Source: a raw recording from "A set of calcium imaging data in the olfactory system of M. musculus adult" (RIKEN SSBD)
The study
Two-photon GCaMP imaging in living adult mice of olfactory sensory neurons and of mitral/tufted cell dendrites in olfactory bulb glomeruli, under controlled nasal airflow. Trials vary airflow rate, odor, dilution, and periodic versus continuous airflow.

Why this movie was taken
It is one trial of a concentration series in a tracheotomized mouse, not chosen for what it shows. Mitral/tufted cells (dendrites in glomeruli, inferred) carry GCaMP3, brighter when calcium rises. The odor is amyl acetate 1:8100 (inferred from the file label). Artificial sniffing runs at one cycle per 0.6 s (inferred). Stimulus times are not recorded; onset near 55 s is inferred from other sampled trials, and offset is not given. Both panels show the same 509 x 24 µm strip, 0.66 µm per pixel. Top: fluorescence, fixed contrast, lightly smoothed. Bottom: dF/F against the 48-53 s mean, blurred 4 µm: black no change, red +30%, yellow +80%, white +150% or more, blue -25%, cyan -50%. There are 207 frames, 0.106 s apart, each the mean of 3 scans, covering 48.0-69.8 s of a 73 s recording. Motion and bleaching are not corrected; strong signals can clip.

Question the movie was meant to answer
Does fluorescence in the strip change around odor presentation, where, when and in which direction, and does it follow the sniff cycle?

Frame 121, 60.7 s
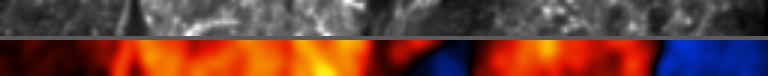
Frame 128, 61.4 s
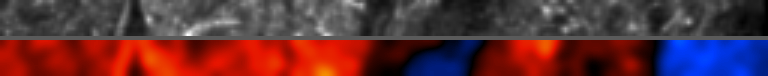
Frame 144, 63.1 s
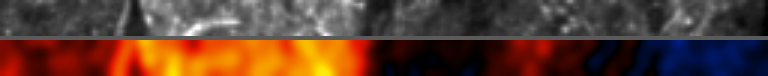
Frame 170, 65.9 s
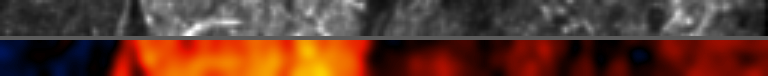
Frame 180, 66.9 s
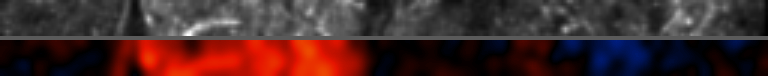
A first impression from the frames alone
One territory dips and then strengthens as the other odor responses end. Seen: near 61.4-61.7 s the third territory returns to baseline and the strongly recruited glomerulus loses most of its remaining signal. The bright stretch passes through its lowest trough of the response so far (about +25%), then its sniff peaks grow over several sniffs to about +65% near 63.6-64.2 s. Before the switch it had been declining slowly. Inference: the regrowth is more than slow decay or indicator kinetics. It could be an off-response, release from inhibition by the glomeruli that fell silent, recovery of sensory terminals from adaptation or presynaptic inhibition as odor falls, or a receptor whose effective drive rises as concentration drops. Persisting post-odor activity in the olfactory bulb is known from other work, but a dip followed by regrowth on a sniff-by-sniff timescale, beside a glomerulus that ends, is more specific. The odor offset time is not recorded.

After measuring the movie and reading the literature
Lingering odor response steps up when odor ends
In one recording, when the odor apparently ended, a patch of a mouse's smell center that was still active grew brighter and pulsed more strongly with each sniff for several seconds, at the same time as two quieted areas nearby recovered; the cause is untested.

What is missing comes first. This is one event in one trial. There is no replicate, valve record, flow record or input-level image, so the offset time and the cause are inferred.

Mitral/tufted dendrites in a long bright stretch respond to amyl acetate from about 55.1 s and remain above baseline at 69.8 s. A more strongly recruited neighbor loses its signal between about 61.0 and 62.3 s, which I take as odor offset. Just then the bright stretch grows. Its sniff peaks rise from +0.51 to +0.66 by 63.6 s. The mean rises in 12 of 14 blocks across the stretch and falls in 1; sniff modulation grows by over 20% in 13 of 14. No similar rise occurred in the other periods tested.

The reader's dip is not a dip of the mean, which stays within 0.005 of the earlier decline. The deep trough comes as modulation grows, and the right territory and the neighbor also have a low trough then. The stretch loses 0.035 per second both before and after. The event is a step of about +0.2 on a slow decline.

Lateral motion, saturation, scan averaging and sampling do not explain it. An axial shift has no direct test.

The main addition is what unexcited areas do. The right territory and a dark strip sink below baseline during odor. All 9 of their 9 blocks rebound at the switch, against 2 of 11 unexcited blocks that were not suppressed. The 9 blocks form only two areas. This coincidence suggests that offset lifts a shared suppression, seen in the bright stretch as extra signal because it is still driven.

Several measurements speak against certainty. The stretch's own modulation was never below its pre-odor level (0 of 14 blocks), so its suppression is inferred. A generic step fits better (R2 0.97) than the suppressed traces (0.77 and 0.83). The stretch's mean recovers later, 62.6 s against 62.1-62.2 s. The neighbor's fall alone predicts it poorly (0.60). The right territory's sniff phase also shifts during odor, and the far left rises briefly, so an airflow change remains a serious rival. Recovery of sensory input as odor clears is another.

The nearest paper opened, PMC13066794, already reports rebound of suppressed mouse glomeruli, long post-odor activity and proposed release of inhibition. OFF and inhibited glomerular responses and cells preferring falling concentration are also known. What may be left is a still-excited territory stepping up at offset with sniff resolution. The source paper could not be opened. I rate this a new case of a known kind.

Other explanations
1. Airflow or delivery change at the valve switch (about 25%). For: the strip changes within one or two sniffs, the far left rises briefly at the same time, a low trough is shared by B, right and G, and the right area's phase moves 90, 61, 79 deg before, during and after odor. Against: B and G had more modulation during odor than before, and the right mean sank slowly. Cannot be excluded without flow records.

2. B-specific response to falling concentration: recovery of sensory neurons or terminals from adaptation or presynaptic inhibition, or a receptor whose drive rises as odor clears (about 22%). For: B's mean lags the other rebounds and B's modulation was never below baseline. Against: does not by itself explain the simultaneous rebound of unexcited areas.

3. OFF response intrinsic to B's mitral/tufted cells (about 8%). Against: B is strongly ON and continues to decline at the same rate. Not excluded.

4. Focus, motion or display artefact (about 5%). Against: registration, structural correlation, low saturation, opposite-sign changes, sampling control. Axial shift untested.

5. GCaMP3 decay alone (rejected): decay cannot raise the cycle mean.

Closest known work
Nearest: PMC13066794 (opened, keyword passages). Mouse mitral/tufted dendrites in glomeruli, 5 s odors, awake, GCaMP6f. Same: rebound excitation of glomeruli suppressed during odor, post-odor activity lasting seconds, release of odor-evoked inhibition proposed. Differs: inverted ON/OFF population patterns. Left as new: a still-excited ON stretch stepping up at offset, resolved sniff by sniff, in one trial; I did not see this in the passages read.

PMC3578271 (opened). Isoamyl acetate among the odorants; 2% of 91 responding glomerular regions had OFF responses and 11% were inhibited. Differs: separate response classes, mainly juxtaglomerular cells.

PMC6397952 (opened). Some mitral/tufted cells respond to concentration decreases between sniffs. Differs: spikes, twofold steps.

PMC8059884 (opened). Glutamate signals on mitral/tufted dendrites can return slowly to baseline after offset. No regrowth in the passages read.

PMC3761593 (tried, not in the open collection). Odor-afterimage paper, known here only as a cited title.

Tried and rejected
- First registration script failed on a library argument; replaced in a check.
- Top-panel dF/F has larger numbers but the same direction; lower-panel values are reported.
- A true dip in B's mean: not found.
- Indicator decay alone: R2 0.46.
- G's fall as sole regressor: R2 0.60; G plus right 0.87.
- Simple multiplicative gain on the local response: blocks with a higher level rose less (r = -0.72, 13 blocks).
- Sampling beat as a cause: control negative.
- Lowered on review: confidence in shared release, because B's modulation never fell below baseline (0 of 14) and a generic step fits better.

